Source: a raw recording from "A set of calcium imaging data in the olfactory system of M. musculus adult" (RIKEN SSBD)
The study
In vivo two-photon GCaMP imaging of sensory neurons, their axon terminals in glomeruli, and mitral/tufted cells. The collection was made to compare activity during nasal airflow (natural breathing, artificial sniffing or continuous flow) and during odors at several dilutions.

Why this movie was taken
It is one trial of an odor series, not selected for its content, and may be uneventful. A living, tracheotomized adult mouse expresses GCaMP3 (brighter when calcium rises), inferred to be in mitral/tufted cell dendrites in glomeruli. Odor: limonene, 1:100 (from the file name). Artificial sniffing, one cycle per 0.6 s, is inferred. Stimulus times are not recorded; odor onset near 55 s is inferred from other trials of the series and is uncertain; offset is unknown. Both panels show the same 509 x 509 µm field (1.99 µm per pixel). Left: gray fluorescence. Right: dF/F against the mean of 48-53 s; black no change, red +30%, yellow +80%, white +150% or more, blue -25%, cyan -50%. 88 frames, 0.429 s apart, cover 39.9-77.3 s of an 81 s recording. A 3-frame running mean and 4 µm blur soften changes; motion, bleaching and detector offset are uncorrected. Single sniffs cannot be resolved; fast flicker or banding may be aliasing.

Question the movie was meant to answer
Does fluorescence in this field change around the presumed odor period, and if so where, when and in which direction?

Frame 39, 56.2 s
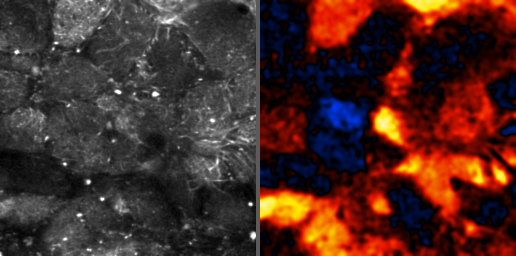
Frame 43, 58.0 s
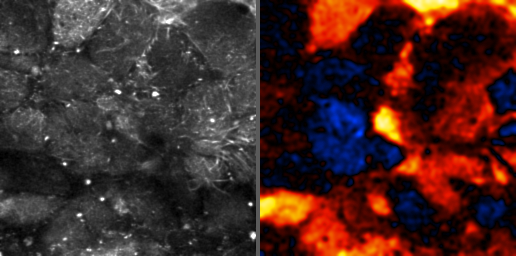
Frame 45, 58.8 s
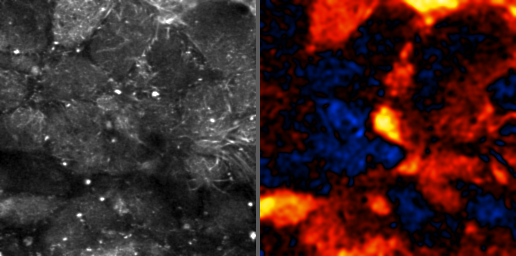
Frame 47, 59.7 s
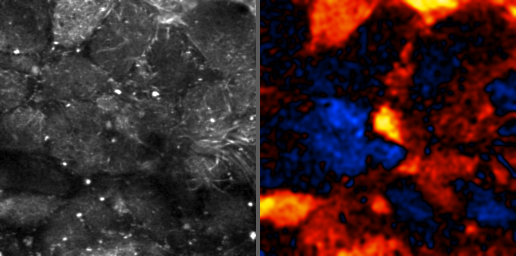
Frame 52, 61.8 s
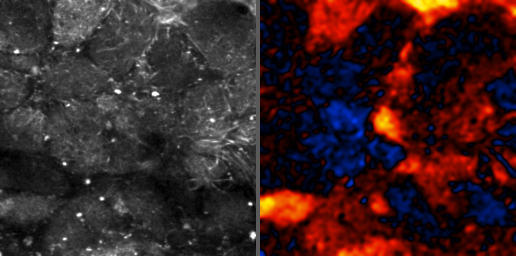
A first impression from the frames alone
Post-odor undershoot does not scale with response size or with apparent adaptation during the odor. Seen: the top-edge domain stays near its high plateau until about 67 s, then collapses and falls up to about 18% below baseline near 69.6 s. The upper-left glomerulus, only moderately excited (peak about 46%), settles at about 13-14% below. The compact domain peaked above 100% at its core and lost about two thirds of its response during the odor, yet returns only to about baseline. The left-edge domain stays above baseline. Inference: if adapted receptors alone caused the undershoot, the most strongly declining domain should undershoot most. Instead the undershoot may depend on how much airflow-driven resting activity a glomerulus has to lose (the upper-left one fluctuated clearly before the odor), or on a separate offset inhibition. This qualifies the adaptation explanation favoured in the notes.

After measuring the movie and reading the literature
Post-odor dip differs between smell-responsive bulb regions
After limonene stops, 2 of 10 activated patches in one mouse's olfactory bulb fall about 10-13% below their pre-odor brightness and their sniff-rhythm ripple drops by about 40-60% in all three trials, while similarly or more strongly activated patches dip little or stay bright.

The tests that would settle cause (stopped airflow, a no-odor blank, sensory terminals, recorded sniff times) could not be run, and one available test went partly against the finding: a straight line through the pre-odor trend predicts most of the dip.

What is seen: when limonene ends, 2 of 10 activated regions fall clearly below baseline in 3 of 3 trials. The upper-left glomerulus, which rose 46-52%, settles at -12 to -13%. The top-edge domain, which rose 105-110%, drops to -13 to -17% and partly recovers. The compact domain, peaking at 90-104%, ends at -2 to -4%; a left-edge domain stays about +15% and decays slowly. The pattern repeats (block r 0.92-0.94), and movement and focus are unlikely. Drift does not explain the abrupt fall, the later slight rise, or a step of -11 to -15% measured across the odor period, but it may set part of the size.

The first description erred twice. The top edge keeps only 0.57-0.58 of its early response, and the compact domain (0.35-0.41) does not decline more than the upper-left glomerulus (0.34), so the argument against adaptation fails. Undershoot is unrelated to peak or fractional decline across ten regions, but does relate to absolute decline (rho -0.71, p 0.02); blocks show weak relations with both declines. 'Does not scale' is only partly right.

The proposed loss of airflow-driven activity gains limited support. A ripple at the frequency where 0.6-s sniffs should alias falls to 0.40-0.59 of its pre-odor size in these two regions, below all pre-odor windows in 3 of 3 trials; no other excited region does this in all trials. In the left-edge domain it rises 2.3-3.1 fold. Ripple ratio tracks post level across regions (rho 0.83), but across separate trials only 0.08-0.68, and 5-s windows overlap in 3 of 6 region-trials. Pre-odor ripple size does not predict the dip, and resting brightness does correlate with it.

My reading, inferred at about 50%: still-adapted receptor neurons respond less to airflow, the dip is capped by resting activity, and lingering excitation masks it elsewhere. Drift and bulbar inhibition remain live.

The nearest opened paper, PMC4585128, reports peripheral, size-independent habituation; PMC8059884 reports suppression through lost glutamate drive and PMC13116878 airflow-driven basal activity. Left as new is the paired dip and ripple loss in one field. The source paper was not readable and may plot it. Modest interest.

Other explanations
1) Slow drift, bleaching or waning resting activity, with baseline at 48-53 s (about 20% as the main cause; a contributor is likely). For: linear extrapolation predicts -9.3% upper-left (measured -12.5) and -9.1% top (measured -10.2), and detrending removes most of the dip. Against: abrupt fall at offset (-14.5 and -40.6%/s at 66.9-69 s) and then an upward slope (+0.28, +0.59%/s); the short step remains -11 to -15%; an exponential fits the top-edge pre-odor trend better and predicts -0.5%, though for upper-left it fits no better than the line and predicts -7.2%; right-hand domain predicted -6.8%, measured -0.7%. 2) Bulbar offset or lateral inhibition (about 20%). For: minimum at the top edge within about 3 s of offset, then partial recovery; it would lower ripple too. Against: nothing direct; not excluded. 3) Blood-volume shading (about 4%): the equally active compact domain hardly dips; not directly tested. 4) Detector-offset or resting-brightness scaling (about 4%): post level correlates with resting gray level (rho -0.65, p 0.029, 11 regions), against my reading; but post/peak within a region, which an offset cannot change, differs: -0.23 to -0.28 upper-left, -0.09 to -0.10 top, -0.02 to -0.05 compact. 5) Motion or focus (about 2%): checks. Masking by slow excitation is part of the best explanation.

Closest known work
Nearest opened: PMC4585128, GCaMP2 glomeruli in mice: 30 s of odor reduces later odor responses uniformly whatever the initial intensity, attributed to receptor-neuron adaptation. Same: habituation not scaled to response size. Differs: tests later odor pulses; no resting-level undershoot in passages read. What is left as new is only the region-specific post-odor dip together with a fall in sniff-frequency ripple, in 2 of 10 regions of one field. PMC8059884 (opened): glutamate onto mitral/tufted cells shows diverse adaptation, slow returns after offset, and suppression below baseline with reduced glutamate. Same: adapting and lingering types, suppression as lost drive. Differs: no regression of post-odor undershoot on peak or decline seen. PMC13116878 (opened): glomerulus-specific basal activity partly driven by airflow, which permits graded decreases; no post-odor undershoot in passages read. PMC5951802 (opened): responses slowly decrease until offset; undershoot not found by the words searched. PMC3578271 (opened): OFF and INHIBITED juxtaglomerular cells, a different cell type. PMC4219419, PMC8275716, PMC8127944 (opened): no matching result in passages found. PMC6986879, PMC3027679 and other hits: openings of abstracts only.

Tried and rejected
Rejected: motion and focus as cause; response size as predictor; resting ripple or pre-odor SD as sufficient predictor. Not rejected: absolute decline (rho -0.71, p 0.02, one of several predictors, n 10); fractional decline (none across regions, -0.24 to -0.56 in blocks); pre-odor drift as a contributor. Ripple ratio as predictor: strong in averages, unstable across trials. A single-exponential fit to left-edge decay was degenerate (99 s, negative plateau) and not used. One script failed part-way and was rerun. Processing check: the 3-frame running mean keeps only 0.18 of the ripple, so ripple sizes are multiplied by 5.4; the same factor applies before and after odor, and neighbouring-frequency amplitudes in the two regions are 0.006-0.018 against ripple of 0.025-0.12. Averaging could blur the offset by about a second but not create a 7-s dip. Blur could mix regions at their edges; both halves of each region agree. Choosing 48-53 s as baseline sets the zero: against the whole pre-odor period the dip is larger, -13 to -16% upper-left and -11 to -12% top. Only 39.9-77.3 s of the recording is in the file, so recovery is not seen.

